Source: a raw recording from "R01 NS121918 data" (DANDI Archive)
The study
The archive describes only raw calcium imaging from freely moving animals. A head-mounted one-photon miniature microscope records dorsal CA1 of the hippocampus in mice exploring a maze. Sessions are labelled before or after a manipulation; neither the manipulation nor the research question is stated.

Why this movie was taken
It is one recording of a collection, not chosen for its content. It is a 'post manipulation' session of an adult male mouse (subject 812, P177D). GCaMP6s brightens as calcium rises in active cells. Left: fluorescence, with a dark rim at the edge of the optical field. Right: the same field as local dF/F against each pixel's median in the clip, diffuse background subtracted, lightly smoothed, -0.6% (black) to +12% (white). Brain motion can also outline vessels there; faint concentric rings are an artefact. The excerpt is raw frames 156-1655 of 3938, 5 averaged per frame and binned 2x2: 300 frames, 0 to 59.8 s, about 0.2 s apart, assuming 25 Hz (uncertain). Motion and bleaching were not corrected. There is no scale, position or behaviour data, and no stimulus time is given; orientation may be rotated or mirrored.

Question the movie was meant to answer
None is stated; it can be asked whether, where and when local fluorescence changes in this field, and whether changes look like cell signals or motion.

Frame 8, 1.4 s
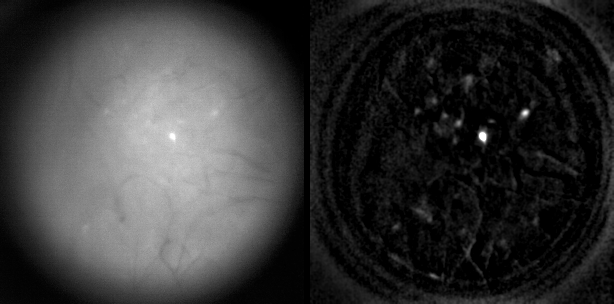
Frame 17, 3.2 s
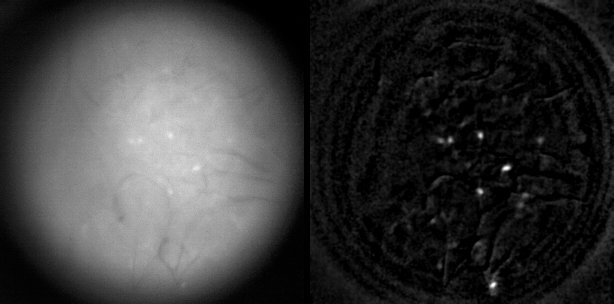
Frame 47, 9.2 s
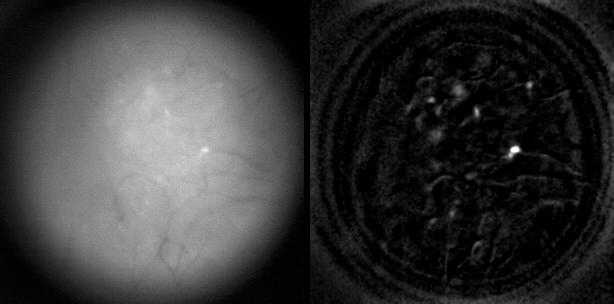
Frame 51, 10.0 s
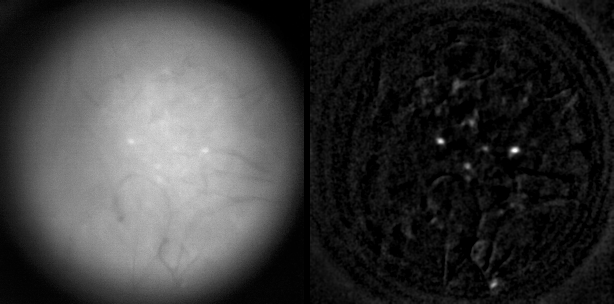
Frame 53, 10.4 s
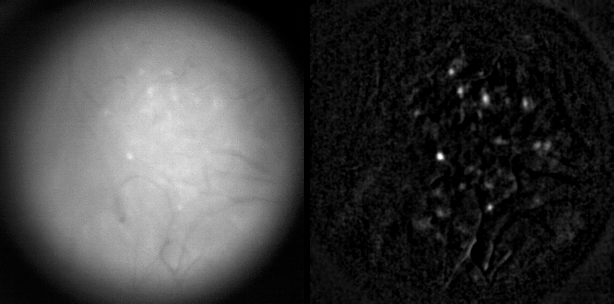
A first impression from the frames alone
CA1 cells from two separate quiet spells reappear together in a third brief quiet spell. The notes mention one loop cell and the central cell returning at 20.8-21.0 s; the close-ups show more. At 21.0 s the central and upper-right cells of 1.4-1.6 s, and both loop cells of 15.2 s, are visible at matching sites to within a small part of a cell's width. The upper-right site is also bright at 14.8-15.2 s, so it joins three spells of low motion and dim glow. Different pause places should recruit different place cells, so a merged set could mean the same place was revisited, that some cells are tied to immobility rather than place, or that remote places were briefly reactivated while still. These readings are inference. The 8-10 s spell used a different cell, and the main loop cell also appears outside pauses (44.0, 59.8 s), so selectivity is partial.

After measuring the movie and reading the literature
Same hippocampal cells light up at several pauses
In one recording from one mouse, four hippocampal cells seen in two earlier pauses lit up together in a third very brief one, but pauses in general did not share cells and the same four also lit up later without a clear pause, so this looks like ordinary repeated activity, perhaps from revisiting places, which could not be tested.

The cause cannot be tested here: there is no position, behaviour or electrical record, and the test most relevant to 'pauses share cells' came out against it. Over eight still spells, pauses shared no more active cells with one another than with moving moments (0.021 vs 0.031).

What is seen is real but narrow: one event in one mouse. After motion correction, the central and upper-right cells of 1.4 s and the two loop cells of 15.2 s, 4 of 4, are active at 20.8-21.2 s, within about half a pixel in spots 6-7 pixels wide. The central cell is saturated at 1.2-2.6 s and at 40.4 s, which affects amplitude only. The third spell is barely a pause: glow dips, but only one frame is really still.

Of seven active ROIs, two came from the first spell and four from the third, one in both. The population resembles 15 s strongly and 1.4 s less, and not 9 s or 50-54 s. Without the four named cells the 1.4 s link disappears. Such merging is not rare: 30% of random pairs of moments have a later window that joins them as strongly, and a best-window count test was null.

The ensemble is not confined to pauses. Six of its seven ROIs, with all four named cells, return at 40.0-40.8 s in a 0.4 s lull between image shifts with little dimming, and two of the cells recur at 17.4 s in motion. Only 6 of 18 events of the four cells overlap a clear still spell. Some of them do favour still or dim frames.

Repeated population sequences are abundant in this and the three other movies, as place coding during repeated passes predicts (established knowledge); reversed repeats also exceed chance in three of four movies, so turning or another shared behaviour fits too. I infer revisits to the same or nearby places at about 60%. Approaches to 21 s resemble both the 15 s and the unrelated 9 s stop, and departures do not match, which weakens that reading.

Could processing have made it? Averaging five raw frames (0.2 s) can make sequential activity look simultaneous. The excerpt covers 1,500 of 3,938 frames, so other pauses are unseen. One-photon projection can overlay cells. The right panel's median baseline is not the source, because I recomputed dF/F from the left panel.

CA1 coding at stops is already described (PMC5576488; PMC13400744); the record reports none of this.

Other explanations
1. Shared behaviour or event other than place, e.g. turning or reward (about 13%). For: fits recurrence with and without full stops. Against: nothing direct; no behaviour data.
2. Cells tied to immobility as such (about 7%). For: UR over-represented in still frames (40% vs 18% chance, p=0.008), loop1 and loop2 in dim frames (48%, p=0.024; 55%, p<0.001). Against: central p=0.054, loop1 p=0.12 and loop2 p=0.085 for still frames; 7 of 84 ROIs pass p<0.05 for still frames and 11 for dim frames where about 4 are expected; still spells share no more cells than still-moving pairs (0.021 vs 0.031), and the 21 s set shares none with five of the eight still spells at 38.8-53.8 s nor with 8.0-9.6 s.
3. Position and stillness jointly, i.e. place cells held on by stopping (about 8% as a necessary explanation). For: central lasts through the first stop, the loop cells through the second. Against: not separable without tracking.
4. Remote reactivation or replay (about 5%). For: a 0.4-0.8 s coactive event mixing two sets. Against: only 7 ROIs, no synchronous peak above the null (10 vs 12), a similar event at 40 s; no LFP, 0.2 s frames.
5. Chance plus selection of a busy field (about 6%). For: random anchor pairs give an equally merged later window 30% of the time, count test p=1.0. Against: three episodes with at least three of four cells (p=0.004) and 0 of 1000 shifted data sets reach both similarities, though shifts break shared behaviour and the cells were chosen because they recur.
6. Motion, focus or neighbouring cells (about 1%). Round spots, sub-pixel agreement, calcium-like decay; but overlapping cells at one spot cannot be fully excluded with one-photon imaging and no demixing.

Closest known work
Nearest, opened: PMC5576488 (passages read). Rat CA1 cells active in movement and in immobility form one continuous spatial representation around stops. Same: stop-related cells inside a wider code. Differs: tracked rats, tetrodes.
PMC13400744 (passages read): CA1 place cells of head-fixed mice keep encoding location during awake immobility, driven by a behaviourally modulated subset. Differs: electrophysiology, known position.
PMC12517686 (abstract only, a check, not opened): synchronous CA1 ensembles in immobility and locomotion at about 25 ms, far faster than can be seen here.
PMC8775446 (abstract only, a check, not opened): miniscope CA1 place cells in freely exploring mice.
Left as new: nothing beyond one more unlabelled example in one mouse.

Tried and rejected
Registration artefact (sub-pixel centroids agree). Threshold dependence (9 settings). Stillness coupling of the population (still-still 0.021 vs still-moving 0.031). Rarity of merging (30% of random anchor pairs; p=1.0). Global synchronous event. The 1.4 s link without the named cells (not significant). A long shared trajectory around 21 s and 40 s (match about 1 s). A check failed on a library argument and was rewritten. The early percentile ranks of 0.4% in checks are about the 21 s window itself and were recomputed without it for similarity. Not run: full 3,938-frame traces, demixing and place overlap, because only this excerpt is available and no tracking exists.

